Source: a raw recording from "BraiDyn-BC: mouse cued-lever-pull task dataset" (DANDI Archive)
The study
25 mice learned over 15 sessions to pull a lever with the right forelimb after a tone for water, while activity across the dorsal cortex was imaged. The same mice were also imaged at rest and, under anaesthesia, during sensory stimulation.

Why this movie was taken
It is a resting-state recording after training day 7, the mouse satiated: no tones or rewards, lever free to pull. Awake head-fixed female VG1-GC#66 (VGluT1-Cre::Ai162, 142 days old) has GCaMP6s in excitatory neurons, imaged through the intact skull; the signal is population activity, not single cells. Olfactory bulbs at top, visual cortex at bottom, left hemisphere on the left. Left panel: blue-excited fluorescence. Right panel: blue minus violet dF/F, reducing blood-flow signals (some remain on vessels), against each pixel's 25th percentile in the clip; -5.0% black, +27.1% white. Excerpt of 59.4 s, 199 frames about 0.3 s apart, each averaging 9 raw frames, so faster events blur. Motion-corrected by the authors; no bleaching correction. Scale not recorded. Lever pulls: 3.8, 4.4, 18.7, 28.9, 33.5, 34.6, 39.5-39.8, 42.6, 49.6, 51.0, 52.4, 53.3, 56.1-56.3, 59.1-59.2 s. Lick contacts: 12.7-18.3, 19.5-21.8, 22.9-23.1 s. Load-sensor body movement is mostly above session average until 30 s, and at or below it after 44 s.

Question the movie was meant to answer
How does cortex-wide activity vary at rest, and does it relate to spontaneous movement?

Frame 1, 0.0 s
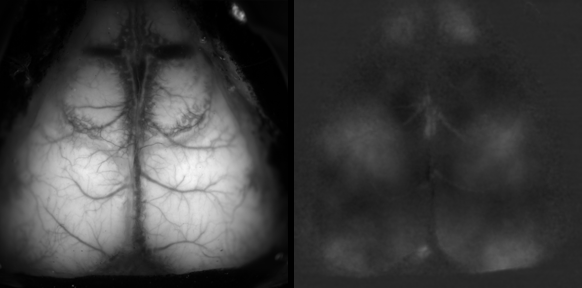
The dorsal cortex of this awake mouse is a sheet of connected areas: motor regions toward the front, somatosensory areas behind and lateral to them, retrosplenial cortex along the midline and visual cortex at the back, with the olfactory bulbs ahead. Excitatory neurons here carry GCaMP6s, which brightens as spiking and synaptic input let calcium in. Each patch of signal therefore pools many cell bodies and their neuropil, and it outlasts the spikes by hundreds of milliseconds. Thalamic input, callosal links between the hemispheres and neuromodulators tied to arousal normally shape such activity. With no tones or rewards, the recording asks how much of it arises internally and how much follows spontaneous movement.

At this moment the cortex is modestly and unevenly active. Both hemispheres show broad, roughly mirrored patches up to about 5% above baseline in what is probably somatosensory cortex. Posterior, probably visual, cortex is about as active, reaching roughly 6% on the right, and the olfactory bulbs are 2-3% above baseline. Frontal motor and medial areas sit near or below baseline. No lever pull has been logged yet in the excerpt, but the load sensor averages five times its session mean over these first two seconds, so postural or whisking input could contribute. The bright midline streaks follow vessels and are probably residual blood-flow signal, not neuronal firing.

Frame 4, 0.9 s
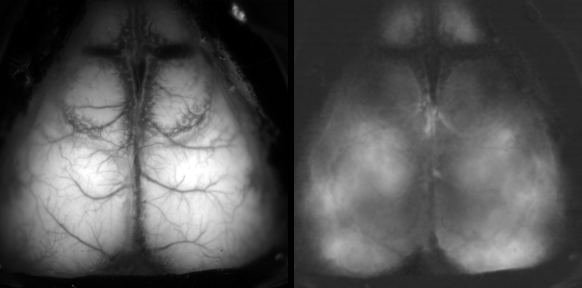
Excitatory populations across both hemispheres are being recruited together. The rise begins in the probable somatosensory patches by 0.3 s, while part of the left posterior cortex is still below baseline. It then strengthens along the lateral margins, and by 0.9 s posterior, probably visual, cortex has joined strongly, with the brightest areas roughly 15% above baseline. Frontal cortex rises less, to about 4-6%, and medial posterior cortex, including the retrosplenial strip, lags behind. This is therefore a broad activation with regional structure, not a uniform brightening.

The near-mirror pattern fits a shared drive, such as an arousal shift or whisking and postural feedback, coordinated through thalamic and callosal connections. No pull is logged until 3.8 s, so lever movement cannot explain it. The load sensor, however, averages five times its session mean over 0-2 s, so the mouse is moving vigorously in some other way and body feedback with raised arousal is a strong candidate. The staggered order need not be a travelling wave, because GCaMP6s rises slowly and each frame pools about 0.3 s.

The olfactory bulbs fade at 0.3 s and then rebound above their starting level, so they partly follow their own input, perhaps sniffing.

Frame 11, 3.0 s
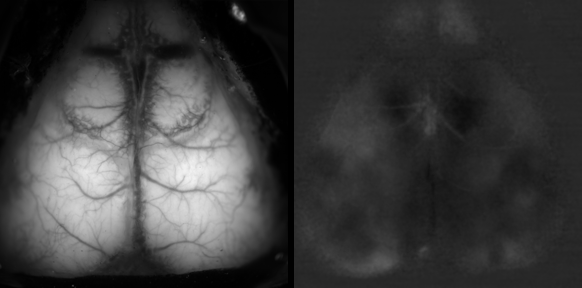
The shared activation peaks and then collapses across both hemispheres. Excitatory populations keep recruiting until about 1.5-1.8 s, when posterior and lateral cortex, probably visual and neighbouring areas, reach roughly 20% or more above baseline. Paired medial patches, perhaps trunk or hindlimb somatosensory cortex, are also strong, while retrosplenial and frontal cortex rise less. By 2.4 s most of the signal has gone, and by 3.0 s much of the cortex is near baseline.

Such a quick, bilateral fall suggests that a common drive ended, perhaps with local inhibition and adaptation helping. Body movement also drops from five times its session average in the first two seconds to slightly below average in the next two, which fits loss of movement feedback or arousal. GCaMP6s clears slowly, so firing probably dropped before the signal did. The medial patches and posterior visual rim fade last, reflecting either their stronger activation or continued input. Two frontal, probably motor, zones dip about 2% below baseline by 3.0 s, but blue-excited fluorescence there stays at or above baseline. The dip appears only when the violet signal is subtracted, so imperfect blood-flow correction explains it better than reduced firing.

The olfactory bulbs rise and fall with cortex, so they share more of this event than I suggested earlier. It ends before the first logged pull.

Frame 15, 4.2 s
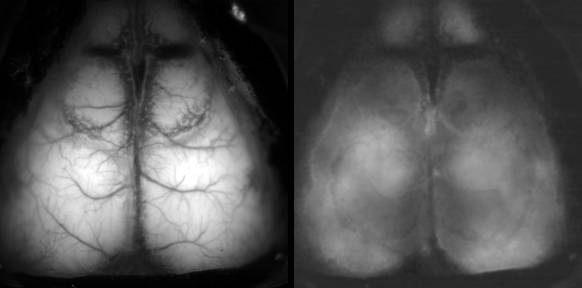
Excitatory populations across both hemispheres sink into a brief lull and are then recruited together again, around the first logged pull at 3.8 s. Through 3.3-3.6 s the olfactory bulbs and parts of posterior cortex fall below baseline, while a left, probably somatosensory, patch stays weakly active. By 3.9 s nearly the whole dorsal cortex has risen, and by 4.2 s paired, probably limb and trunk somatosensory, areas reach about 15%, with the posterior visual rim and bulbs also strong. Frontal motor and medial posterior cortex rise less.

A right-forelimb pull alone should favour left sensorimotor cortex, yet the left is only slightly stronger. The pull probably belongs to a wider bout of movement and arousal, with body feedback and neuromodulators engaging both sides. The load sensor supports this: it is slightly below average over 2-4 s, around the lull, and over three times average from 4 s. With 0.3 s averaging, the frames cannot show whether cortex leads or follows the pull. Bright vessels and midline at 3.9 s are probably blood-flow signal, which cannot explain the broad patches.

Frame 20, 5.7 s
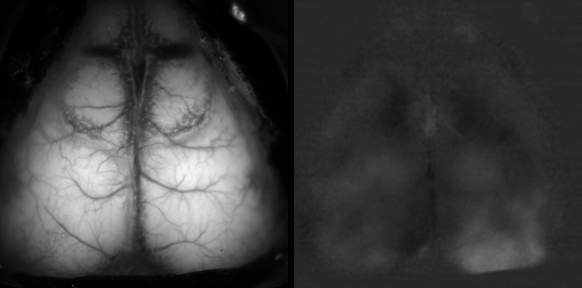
The activation shifts toward the back of the cortex before it shuts down. Probable limb and trunk somatosensory populations are strongest at about 4.2-4.5 s, around the second pull (4.4 s), then start fading while posterior, probably visual, cortex keeps rising to over 20% at 4.8 s, most strongly on the left. The olfactory bulbs also peak at 4.5-4.8 s. Most of the signal collapses between 5.1 and 5.7 s.

This order suggests that body feedback is followed by a later or longer drive to visual cortex, perhaps from arousal, movement-related input or an eye movement. Spread between areas is also possible, and none of these can be separated here. The right visual area remains clearly active at 5.7 s although the left peaked higher and has nearly reached baseline. Slow GCaMP6s decay alone would not produce that, so right visual cortex probably keeps receiving input.

Paired frontal zones again dip slightly below baseline, as after the first event. Blue-excited fluorescence there again stays above baseline, so this looks like imperfect blood-flow correction more than a recurring lull in firing.

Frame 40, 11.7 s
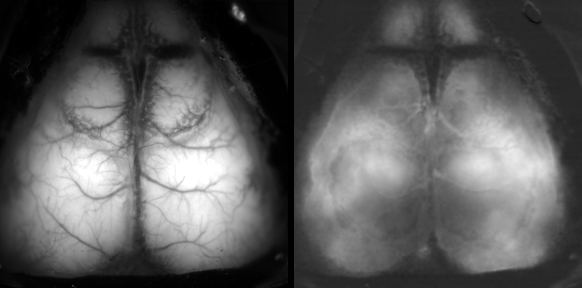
Excitatory populations now pass through several distinct regional patterns before a much larger bilateral activation. At 6.6 s, paired frontolateral, probably motor, areas are active while neighbouring somatosensory cortex is near or below baseline, so frontal cortex can engage separately. At 6.9 s posterolateral, probably visual, foci briefly reach about 8-10%, stronger on the right. By 8.7 s a modest shared rise is again strongest in such paired foci, which are still visible at 9.6 s.

The olfactory bulbs sink about 4% below baseline during the 6.9 s visual rise, and stay active through 10.8 s while posterior cortex falls below baseline. They had shared the earlier large events, so a common drive seems to be joined by the bulbs' own input, perhaps sniffing.

By 11.7 s nearly the whole cortex is recruited, with probable limb, trunk and lateral somatosensory areas near or above 20% and medial posterior cortex lagging. No pull is logged here, and the first lick contact comes about 1 s later, but body movement averages 2.5 times its session mean over 10-12 s. Postural or preparatory orofacial movement with arousal could therefore drive it, although internal activity remains possible.

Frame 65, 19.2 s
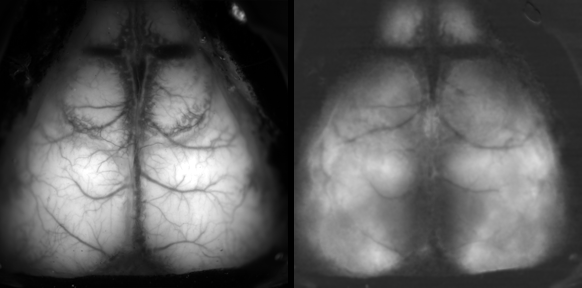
Cortex goes from global recruitment to a sustained, more selective state during licking, then re-engages its medial areas around a pull. At 12.9 s, just after lick contacts begin, activation peaks: the left probable hindlimb or trunk patch and lateral somatosensory cortex reach the top of the scale, about 27%. The medial patches then fade to roughly 4-9% by 15.6-16.8 s, while bilateral frontolateral and lateral cortex stays active through 18.0 s at about 10-20%. That persistence far exceeds GCaMP6s decay, so input continues. Tongue and jaw output is one likely source. In task recordings of this mouse, however, licking raises frontolateral and medial areas but barely this lateral site, so whisking or body movement, which is also high here, may be needed to explain it.

Posterior visual cortex varies separately, with a left focus brightening at 18.0 s. The olfactory bulbs fade unequally: the right falls from about 15% to 3% by 15.0 s while the left stays near 11%, and only the right dips below baseline before both rebound by 19.2 s.

By 19.2 s both medial patches are active again. A broad rise already begins at 18.3 s, before the 18.7 s pull, and body movement averages four times its session mean over 18-20 s. Wider movement or arousal fits better than right-forelimb feedback alone. Brighter midline vessels probably reflect residual blood flow, so the medial posterior dip is not clear evidence of suppressed firing.

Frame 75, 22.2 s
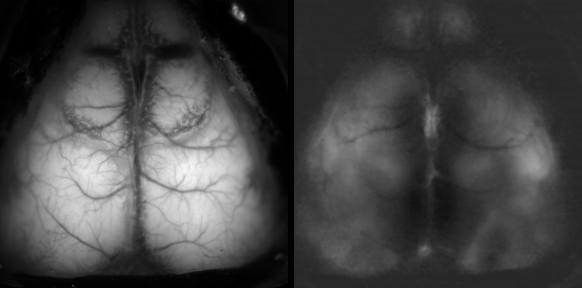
The cortex repeats the licking pattern: shared activation subsides while frontolateral and lateral circuits stay engaged. As lick contacts resume at 19.5 s, the medial, probably hindlimb or trunk, patches, visual cortex and olfactory bulbs fade, mostly by 20.7 s. Frontolateral and lateral cortex outlasts them. A right lateral, perhaps face, mouth or whisker somatosensory, focus stays near 18-22% through 21.6 s. Such persistence needs continuing input, perhaps from the tongue, jaw or whiskers. Its right-sided bias may mean uneven contact or whisking.

The medial patches partly recover at 21.3 s, so limb or postural drive is not fully off during licking; body movement still averages about twice its session mean. By 22.2 s, in the pause after contacts stop at 21.8 s, nearly all areas have dimmed together and the right focus is weaker but still clear. Its fade fits a link to licking, but because the whole cortex dims, it could equally follow falling movement or arousal.

Right visual cortex splits into an active rim, brightest medially, around a quieter centre, suggesting visual subareas diverge. Medial posterior cortex falls about 2% below baseline only after the violet subtraction, so this is not clear evidence of suppressed firing.

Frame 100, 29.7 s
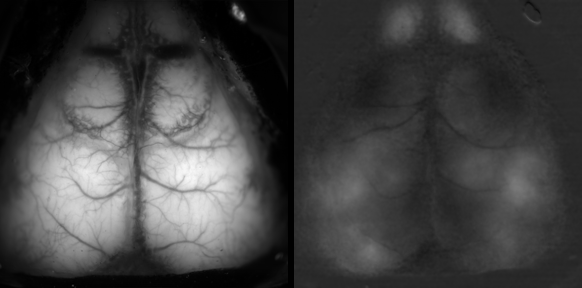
Licking ends in one more global recruitment, and then the cortex drops into a quiet state before a broad but modest response around a pull. At 23.4-23.7 s, just after the last contacts, excitatory populations rise across both hemispheres, and the right lateral focus jumps from about 7% in the preceding pause to above 20%. By 24.6 s the frontolateral areas and this focus have faded, while the medial, probably limb or trunk, patches and olfactory bulbs remain strong. The focus thus follows the cortex-wide surge as well as licking, so lick feedback is not its only possible source.

At 25.8 s both visual areas fall to about 5% or more below baseline, much deeper than the medial patches. Blue-excited fluorescence falls just as far with almost no violet change, so visual firing probably withdrew, through lost drive or inhibition, and blood-volume error explains little. Bulbs recover at 27.3 s while cortex stays weak, and lateral and frontolateral cortex then dips to about 4-5% below baseline.

Around the 28.9 s pull, cortex climbs again: by 29.1-29.4 s both hemispheres rise, with paired foci behind the earlier lateral site, perhaps whisker cortex, at roughly 11-14%, and frontolateral cortex 2-3% above baseline. By 29.7 s frontolateral cortex is back at or below baseline and the bulbs, these foci and a left visual focus remain. The pull therefore accompanies a broad, bilateral response, though far weaker than the earlier global events.

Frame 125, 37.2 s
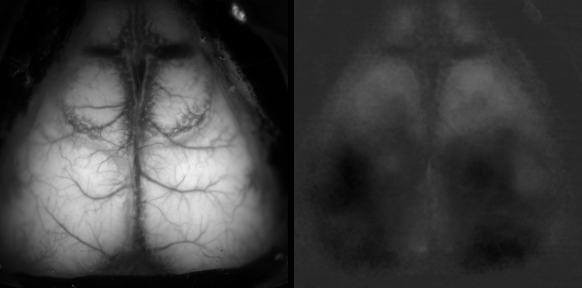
Cortical activity moves through separate networks into a two-pull bout. At 30.9 s both probable visual areas reach roughly 10% while frontal and anterolateral cortex is below baseline. By 32.1 s visual cortex has faded and paired strips along the midline, probably retrosplenial and medial motor cortex, are weakly active. Blue-excited fluorescence rises in the retrosplenial strip too, so retrosplenial cortex can engage separately. No pull or lick is logged then, so internal drive or unlogged movement is possible.

After the 33.5 s pull the rise becomes clearly left-sided. By 34.2 s, before the second pull at 34.6 s, the left medial somatosensory patch reaches about 19% against 11% on the right, a left lateral focus 16% against 8%, and a small left frontal, probably forelimb motor, focus 9% against 4-5%. Left sensorimotor bias suits right-forelimb output and feedback, so the medial patch may include forelimb cortex; a left visual focus is also stronger and needs another input. The second pull holds this pattern at 34.8 s without enlarging it.

Most cortex collapses by 36.0 s, while the bulbs stay active. At 36.6 s visual cortex briefly flickers to 6-8%, and by 37.2 s both frontal, probably motor, areas hold about 5-7% as somatosensory and visual cortex sits 2-4% below baseline. That front-back opposition suggests separate frontal drive, although the blue-excited dip is only about 1-3%, so the violet subtraction deepens the troughs.

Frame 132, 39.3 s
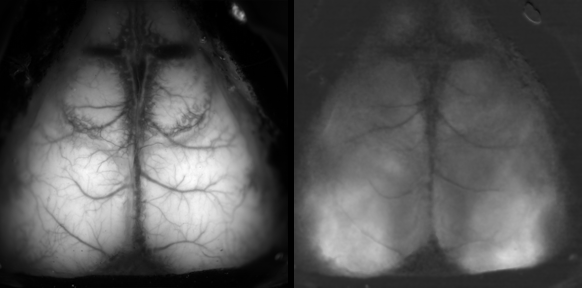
Visual cortex switches abruptly from quiet to strongly active, after frontal cortex has engaged and disengaged. At 37.8 s paired frontolateral, probably motor, strips strengthen to roughly 7% while the olfactory bulbs fall below baseline. By 38.4 s the frontal signal has faded, so this was a separate episode rather than a continuous ramp toward the next pull. The bulbs' opposite swing again points to their own input.

From 38.7 s frontal and somatosensory populations rise modestly, with a left medial, probably limb, focus clearest at 39.0 s, when much of visual cortex is still low. Within one frame, by 39.3 s, both visual areas reach about 15-20% and retrosplenial cortex about 9%. Such a fast bilateral jump implies near-synchronous drive, perhaps from arousal, an eye movement or movement onset. The pull logged at 39.5-39.8 s starts within this frame's averaging window, so the order is not resolved. Feedback from the completed pull cannot start the jump, but preparation or the first part of the pull could contribute. Displaced vessel edges here are not good evidence of body movement, because the tiny image shift of about 0.1 pixel tracks the front-back activity pattern; it cannot produce the broad visual rise.

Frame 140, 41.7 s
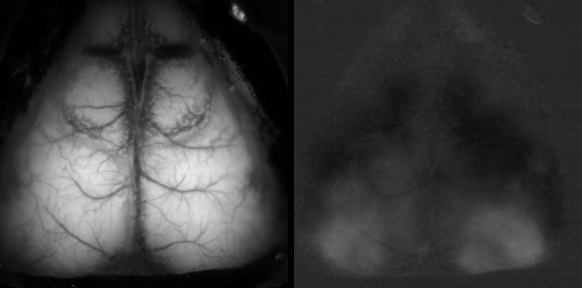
Activation passes from visual to somatosensory cortex during the pull, then visual cortex fires again almost alone. At 39.6 s both visual areas are near the top of the scale as paired medial, probably limb and trunk, populations rise sharply. By 40.2 s visual cortex has faded to about half while these patches and the olfactory bulbs stay strong, fitting feedback from the 39.5-39.8 s pull and wider body movement. The left patch is somewhat stronger, as right-forelimb input predicts, but both sides engage.

Somatosensory cortex and bulbs then decline. At 41.1-41.4 s both visual areas rebound to about 15-20% while frontal and lateral somatosensory cortex lies near or slightly below baseline. No pull or lick is logged then, so an eye movement, visual input or internal drive is plausible. The fall to about 5% by 41.7 s seems fast for GCaMP6s clearance. Blue-excited fluorescence drops by as much in the same frame while the violet signal hardly changes, so it is not a correction error and the visual firing probably stopped abruptly.

Visual activity leads here, so the somatosensory-to-visual order at 4.2-4.8 s is not a fixed sequence; separate drives fit better.

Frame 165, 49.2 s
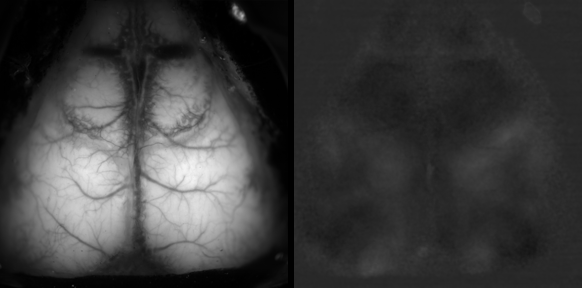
After one more movement-linked activation, excitatory populations across the cortex fall silent together, then return as weaker, separate regional networks. At 42.3 s, before the 42.6 s pull, paired frontal motor areas reach about 9% while visual cortex drops about 5% below baseline. By 42.9 s, just after the pull, medial and lateral somatosensory cortex and the olfactory bulbs are active, slightly more on the left. This frontal-then-somatosensory order fits motor preparation followed by limb feedback within a wider movement.

By 44.1 s nearly all cortex and the bulbs are below baseline, posterior right most deeply; only left frontal and left lateral foci stay slightly active. Blue-excited fluorescence falls as far or further, with only a small violet change, so this is mainly lost calcium signal, perhaps from withdrawn arousal drive or inhibition.

Body movement is now far below average and no pull is logged until 49.6 s. Yet visual and frontolateral cortex rise together to about 6-8% at 45.3 s, right visual cortex holds about 8% at 45.6 s, and at 47.1 s paired frontal motor areas jump to about 10-12% as visual cortex dips. Weak bilateral somatosensory activity follows at 48.0 s and fades by 49.2 s. Internal drive can probably sustain these patterns, while strong global recruitment may depend more on movement or arousal.

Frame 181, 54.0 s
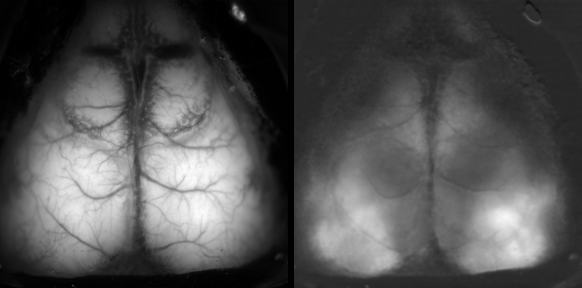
The cortex moves from weak, local activity to a strong activation of a different set of areas. After the 49.6 s pull, somatosensory cortex rises only to about 6%, and a left visual focus near 8% persists at 50.7 s while most cortex sinks below baseline. The 51.0 s pull is followed by a modest rise, mostly in the olfactory bulbs and right visual cortex, which reaches about 10% at 51.3 s, with frontolateral cortex following weakly. At 52.5 s left visual cortex falls below baseline while a right focus stays weakly active. Three pulls thus bring little somatosensory recruitment, so a pull alone does not set response size.

From 53.1 s visual cortex builds, right first, and by 54.0 s the right approaches 25% and the left 20%. Retrosplenial and medial frontal cortex join at roughly 8-11%, leaving the probable limb and trunk patches as dimmer islands. Visual input, an eye movement or arousal could engage this visual-midline network together, and it resembles the visual-led pattern at 39.3 s. The 53.3 s pull may contribute. Body movement averages half its session mean, so strong activation needs no large body movement, though small movements remain possible.

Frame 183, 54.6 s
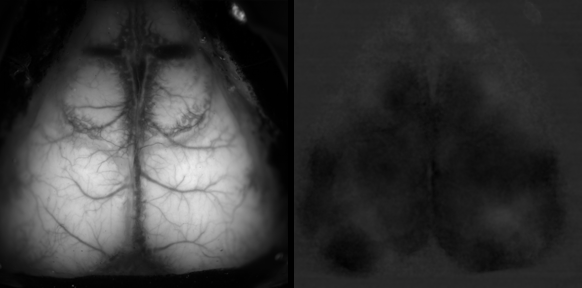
The visual-retrosplenial activation shuts down almost as abruptly as it built, and excitatory populations across most of the cortex enter another shared trough. By 54.3 s both visual areas drop from about 20% to under 10%, and the retrosplenial and medial frontal strips return close to baseline. By 54.6 s most cortex lies a few percent below it. Losing these areas together fits withdrawal of a common drive, probably with recurrent inhibition.

The fall looks fast for GCaMP6s clearance. It is just as steep in the blue-excited fluorescence, from about 17% to 4-5% in one frame, while the violet signal changes by only a point. Imperfect blood-flow correction therefore cannot account for it, and firing must have dropped sharply.

Shutdown is uneven: left posterior visual cortex falls deepest, while the right focus that had been strongest stays near baseline, reflecting its higher start or some remaining input. The olfactory bulbs stay slightly above baseline, again partly independent. No pull or lick is logged here, so neither marks the collapse; an unlogged movement or an arousal change might.

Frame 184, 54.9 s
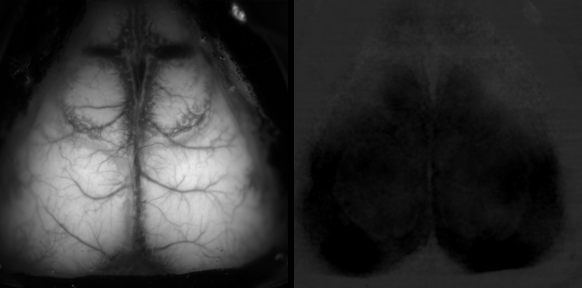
The shared trough deepens and becomes nearly symmetric, as excitatory populations across both hemispheres reach one of their quietest states in the excerpt. Most cortex now lies roughly 3-4% below its own 25th-percentile baseline. Both posterior visual rims and parts of the lateral margins reach the -5% display floor, so their true depth is hidden. Frontolateral cortex stays close to baseline, and tissue beyond the cortex barely changes, so a uniform loss of illumination cannot explain the fall.

The right visual focus has now almost merged into the low background. This favours calcium clearing from a higher start, or input that ended slightly later, over sustained drive. The olfactory bulbs also slip to about baseline, joining the decline more weakly.

Lost common drive with inhibition or adaptation remains likely. Visual cortex, the most active area a second earlier, falls deepest, which fits adaptation. Its blue-excited fluorescence is 7-9% below baseline and the violet signal has moved by only a point or two since 54.3 s, so blood-volume error can be at most a small part. No pull or lick is logged here.

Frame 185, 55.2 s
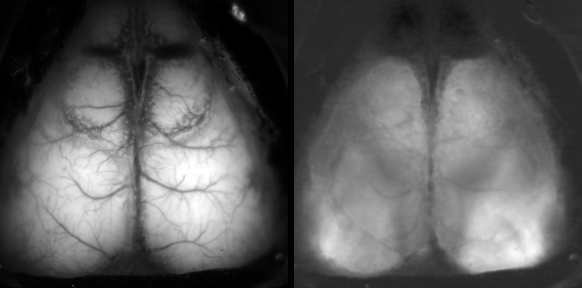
Excitatory populations flip from the shared trough to strong bilateral activation within one frame, and the raw fluorescence brightens too. Both visual areas rebound from near the display floor. The right reaches roughly 25% across a broad territory, while the left is nearly that bright mainly along its lateral edge. Frontal motor cortex rises to about 12-13% and retrosplenial cortex to about 11%, while the probable limb and trunk patches are somewhat dimmer.

The visual-retrosplenial core of the 54.0 s pattern returns, but frontal cortex, only about 4% then, and lateral somatosensory cortex now join fully. A brief common drive, such as arousal, visual input or an eye movement, has probably re-engaged the network and spread more widely. In other work, synchronized states of quiet waking also show large, slow cortical fluctuations [PMC6476345], which is also possible here.

The speed weakens slow blood-volume error or lasting adaptation as main causes of the trough. The olfactory bulbs instead stay about 2% below baseline, again diverging from cortex. The next pull comes 0.9 s later, so its feedback cannot start this, though preparation or unlogged movement might.

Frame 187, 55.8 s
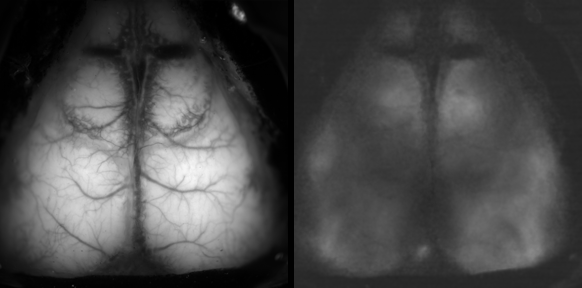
Excitatory populations carry the bilateral activation to its cortex-wide peak, extend it forward and sideways, then shut most of it down. At 55.5 s visual cortex holds roughly level, slightly past its peak only on parts of the right, while both frontal motor areas rise to about 16% and both lateral, probably somatosensory, margins strengthen, the right most. This staggering suggests area-specific input on top of the common drive. By 55.8 s visual cortex drops to roughly 4-10% and retrosplenial cortex returns near baseline, with the raw fluorescence dimming too.

Two frontal motor foci and the lateral margins, especially the right, remain at about 7-9%. Preparation for the pull at 56.1 s could sustain the frontal foci, but they are not stronger on the left, as a right-forelimb command alone would predict. Whisking or postural activity is an alternative. The collapse precedes that pull, so the pull cannot cause it. It again looks fast for GCaMP6s clearance, yet blue-excited fluorescence falls equally steeply, so correction error is not the reason.

The olfactory bulbs instead recover to a few percent above baseline, opposing cortex again. The small bright posterior midline spot probably reflects a vessel.

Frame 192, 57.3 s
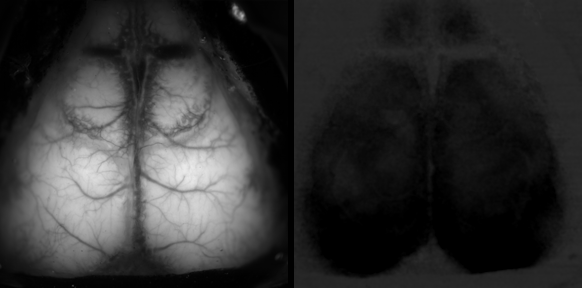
Excitatory populations pass through a brief, local response around the 56.1-56.3 s pull, then sink into the deepest shared trough so far. By 56.1 s most cortex is near baseline. At 56.4 s paired posterolateral, probably lateral visual, foci reach about 7%, stronger on the left, alongside lateral, probably whisker or face somatosensory, foci and the olfactory bulbs. The probable medial limb patches stay quiet, so this pull again brings little limb-area recruitment; whisking or sniffing may accompany it.

The visual foci fade by 56.7 s, while the lateral somatosensory foci and bulbs persist. Posterior visual cortex falls to the display floor at 57.0 s, and by 57.3 s the quiet extends forward across both hemispheres. The left lateral focus fades last, perhaps reflecting lingering sensory input.

The bulbs now also drop below baseline, suggesting broader loss of arousal drive, with inhibition or blood-flow error contributing. Bleaching is too slow to produce this fall, and stable signal outside the brain argues against dimmer illumination.

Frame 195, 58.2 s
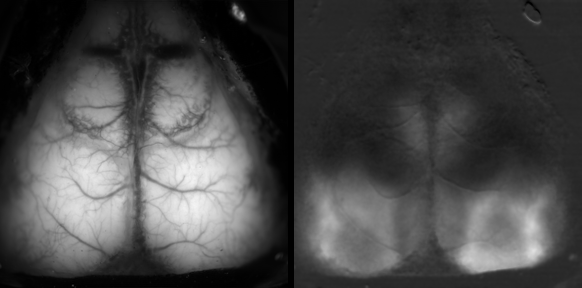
Excitatory populations in visual cortex escape the shared trough first, on the right, and then the visual-retrosplenial-medial frontal network switches on in both hemispheres. At 57.6 s right posterior cortex starts to lift while right lateral, probably somatosensory, cortex sinks to the display floor; by 57.9 s the right visual area is just above baseline. Within the next frame its rim reaches roughly 17-20% and the left about 10-15%, with paired retrosplenial areas near 7-8% and medial frontal areas near 5%.

Somatosensory cortex stays near or slightly below baseline and the olfactory bulbs only return close to it, so this is more selective than the similar events at 54.0 and 55.2 s. On both sides, most clearly on the right, the visual response forms a rim around a dimmer centre of about 8-9%, perhaps primary visual cortex bordered by higher visual areas, or uneven retinotopic drive from an eye movement. The right centre was among the brightest sites at 54.0 s, so it is not a fixed shadow.

The next pull is 0.9 s away, so its feedback cannot be the cause. Displaced edges at vessels and outside the brain reflect an image shift of only 0.16 pixel that tracks the activity pattern, so they are weak evidence of a body movement. The early right-sided rise favours visual or internal drive contributing.

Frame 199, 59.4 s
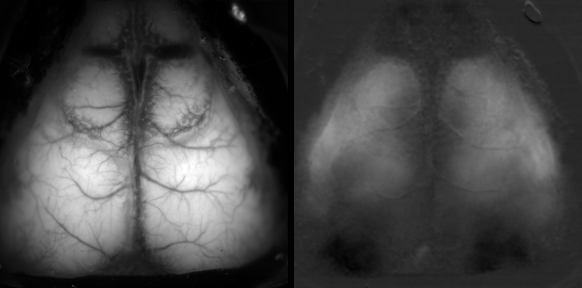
Excitatory populations switch from the visual-retrosplenial network to a frontal-somatosensory one, through a short trough. By 58.5 s visual cortex loses most of its signal, and the centre of each visual area is already near baseline while its rim keeps about 5-7%. By 58.8 s a compact centre in each hemisphere falls to 4-5% below baseline, near the display floor, while retrosplenial and medial frontal strips fade more slowly. Both visual areas thus show an area-like hole, supporting primary visual cortex ringed by higher visual areas. Blue-excited fluorescence shows the same dark centres, so blood-flow correction does not create them; inhibition or faster loss of drive is plausible.

At 59.1 s, with the 59.1-59.2 s pull, both frontal motor areas jump from about 1% below baseline to 9% above it, somatosensory cortex begins to rise, and the olfactory bulbs dip a point or two further below baseline. By 59.4 s lateral, probably face or whisker, and limb or trunk somatosensory areas strengthen to about 7-11%, and the bulbs recover. This order fits motor output followed by sensory feedback, but the bilateral pattern implies wider movement or arousal, and frame averaging hides which leads. Pulls therefore accompany, but do not dictate, cortex-wide states here.

